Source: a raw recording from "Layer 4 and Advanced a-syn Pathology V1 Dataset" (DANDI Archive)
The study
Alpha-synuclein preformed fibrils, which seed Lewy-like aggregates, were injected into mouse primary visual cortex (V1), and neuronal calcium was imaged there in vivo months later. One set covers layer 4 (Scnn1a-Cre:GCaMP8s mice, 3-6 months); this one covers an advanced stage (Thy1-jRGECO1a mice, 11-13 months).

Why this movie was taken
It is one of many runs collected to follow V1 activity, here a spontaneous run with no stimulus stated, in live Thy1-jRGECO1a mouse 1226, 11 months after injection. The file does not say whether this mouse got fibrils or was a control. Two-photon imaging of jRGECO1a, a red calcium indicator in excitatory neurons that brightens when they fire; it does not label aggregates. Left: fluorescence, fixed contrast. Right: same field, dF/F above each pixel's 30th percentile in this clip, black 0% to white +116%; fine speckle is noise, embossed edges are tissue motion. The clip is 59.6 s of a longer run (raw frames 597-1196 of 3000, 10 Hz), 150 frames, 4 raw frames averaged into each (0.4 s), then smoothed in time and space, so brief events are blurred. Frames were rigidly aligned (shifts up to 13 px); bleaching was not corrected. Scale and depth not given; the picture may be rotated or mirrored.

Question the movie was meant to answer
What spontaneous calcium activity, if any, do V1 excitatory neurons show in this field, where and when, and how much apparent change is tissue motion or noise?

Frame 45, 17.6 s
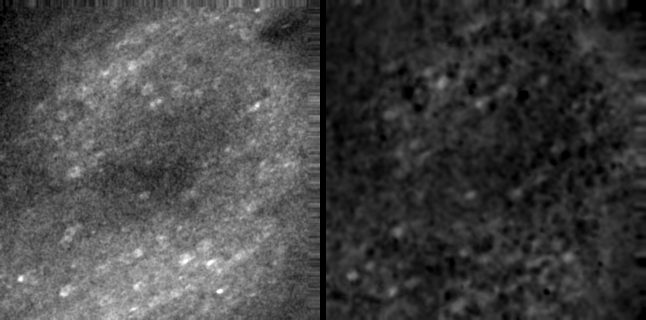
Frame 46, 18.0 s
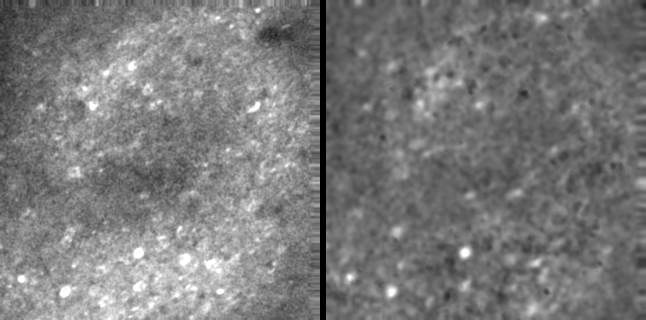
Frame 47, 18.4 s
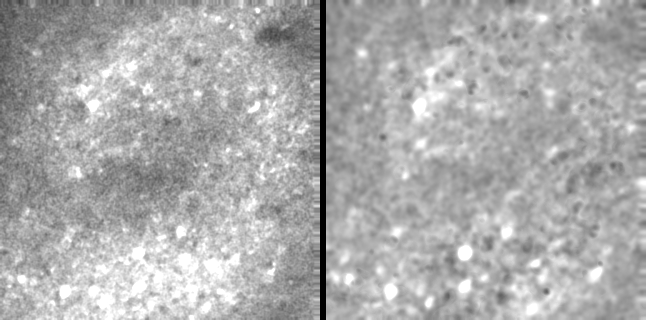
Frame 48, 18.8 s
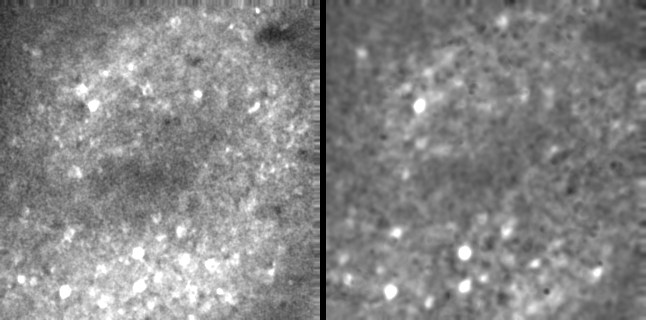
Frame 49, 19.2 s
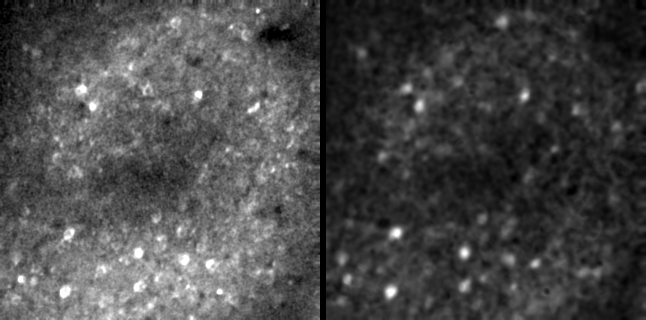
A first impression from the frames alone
A field-wide flash lasting about a second, nearly uniform, with uneven neuronal recruitment on top. Seen: within 0.8 s the haze rises to roughly 80% dF/F and is nearly gone by 19.2-19.6 s, while a few cells saturate and outlast it. Raw light rises even in the vessel-like gap and the darkest corner, so part of the change looks added to the image rather than scaled with tissue brightness. Known: arousal can raise V1 activity, and some indicator-expressing transgenic mice show brief interictal-like population events. Inference: three readings compete. They are an arousal-linked burst, an abnormally synchronous discharge in an old and possibly fibril-injected cortex, or a light or background change coinciding with some real firing. The movement just before favours arousal, but the brevity and uniformity leave the other two open.

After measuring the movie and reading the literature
Most of the brain-wide flash is flat light
In one clip, a one-second brightening that looks like a patch of mouse visual cortex firing all at once is about two-thirds a nearly even veil of extra light of unproven origin, lying over a smaller, longer rise that does follow the tissue.

First, what could not be tested: no 10 Hz frames, laser-off recording, depth stack or behaviour were available, so the source of the extra light is inferred.

The first reader's description holds. In 1 of 6 clips, once, the whole field brightens by a median of 86% at 18.4 s and fades within about a second. It does not mean that the imaged neurons all fired that strongly.

If labelled tissue itself brightened, bright regions should gain much more light than dark ones. Other fluctuations in this clip do that, with almost no flat share before 40 s of frames and during the later dip. The flash does not: about 73 of ~109 units are equal across the field, and only ~27% scales with resting brightness (bootstrap 67-79 and 22-32%). A synthetic +86% tissue-scaled event, even blurred, reads as 83-86% in the same coarse fit. In held-out regions the shadow and the corner each gained 98 units, where the mixed model predicts 100 and a purely scaled one 76; bright tissue gained 120 against 116 and 142. Noise grows as for detected photons, so this is not an electronic jump.

The two parts differ in time. The flat part peaks at frame 47 and is gone by 49; the scaled part peaks at 48 and is still 20-23% at 49. At frames 49-50, 19-20 of 118 cell sites stand out against 9-10 of 200 control spots, no more than at a much weaker brightening at 42 s. Blur lowers cell contrast, so this is weak support.

Several measurements go against a simple stray-light story. Only 1 of 3 blur episodes has a flat pulse, and the second, weaker pulse follows no blur. The vessel gained 83 units, not the predicted 96, although its resting level is clipped by the display. Corner contrast rises 1.02-1.73-fold depending on its surround. Changes in other movies carry flat shares from -0.28 to 0.28.

I favour stray light over a modest activity rise (about 0.5), with diffuse fluorescence from above the focal plane next (about 0.27); two-photon imaging is known to gather more of it with depth. Recurrent interictal-like events, the nearest published case, are not supported: 0 of 5 other clips show a flat pulse above 7%, though each is only a minute long. Fibril-linked hyperactivity is published, but this mouse's treatment is unknown and one event cannot bear on it.

Averaging and smoothing could lengthen the event but not flatten it in space; saturation could, but the split is already there at frame 46. Practical consequence: dF/F at the peak overstates the tissue response about threefold, most in dim pixels.

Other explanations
1. Diffuse out-of-focus fluorescence from superficial neuropil (about 0.27). For: a real scaled rise coincides in both flat pulses; the indicator is fast enough (half-decay 110-180 ms); vessel gain is somewhat low. Against: it should be shaded in corner and shadow as other fluctuations of this clip are. Not excluded.
2. Synchronous, interictal-like discharge of the imaged neurons as the main source (about 0.07). For: brief, large; saturation and blur limit the cell test. Against: scaled part only 23-31% of resting brightness, held-out landmarks miss the proportional prediction by ~22 units, cell counts no higher than at 42 s, 0 of 5 other clips.
3. Arousal burst alone (about 0.07). Could be the scaled part; does not give the flat part. No running or pupil record.
4. Depth shift or blur alone (about 0.05). The other two blur episodes give flat <=10 and landmarks stay in place; no depth stack.
5. Detector gain or electronic offset (about 0.01): contradicted by variance/mean.
6. Processing: see tried_and_rejected.

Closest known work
Nearest opened: PMC5604087 (passages), interictal-like events in GCaMP6 transgenic mice, also visible as the mean of a two-photon field. Same: brief field-wide rise in an indicator mouse. Different: those recur at >0.1 Hz, stereotyped, with LFP; Thy1 line GP4.3 0 of 2. Here one large pulse, mostly flat. What is left as new: nothing biological that is shown.
PMC6181368 (passages): Thy1-jRGECO1a lines, half-decay 110-180 ms; no such event in the passages returned.
PMC8643497 (passages): fibril-seeded mice, raised spontaneous activity, whisking response and synchrony in somatosensory cortex; different area and seeding site, neuropil-corrected cells.
PMC6984806 (passages): out-of-focus fluorescence grows with depth in densely labelled cortex; supports rival 1 in principle, no flash.
PMC10089924 (passages): movement- and arousal-linked activity in mouse visual cortex; relevant only to the scaled part.
PMC11733020 (passages): hyperexcitable aggregate-bearing motor-cortex neurons, patch recordings; not population flashes.
Searches for a published stray-light artefact of this kind: no direct match.

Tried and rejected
Offset or gain jump: noise-mean scaling. Regression dilution and baseline error: independent baseline and bootstrap. Blur faking flatness: coarse fit with synthetic controls.
Could processing have made it? Averaging 4 raw frames and 1-2-1 smoothing stretch the event in time but act alike on every pixel, so they cannot by themselves create spatial flatness. Saturation (2.8% of pixels at frame 47) clips bright tissue and would favour flatness, but frame 46, with 0.5% saturated, already gives flat 46 / 15%. The display floor clips the vessel at rest, so vessel evidence was demoted. Excerpting to 60 of 300 s limits any recurrence claim.
Withdrawn from the first draft: that the flat pulse is tied to movement (1 of 3 blur episodes, 1 of 2 pulses), and the use of vessel contrast as evidence. Cell recruitment at the peak was not trusted.

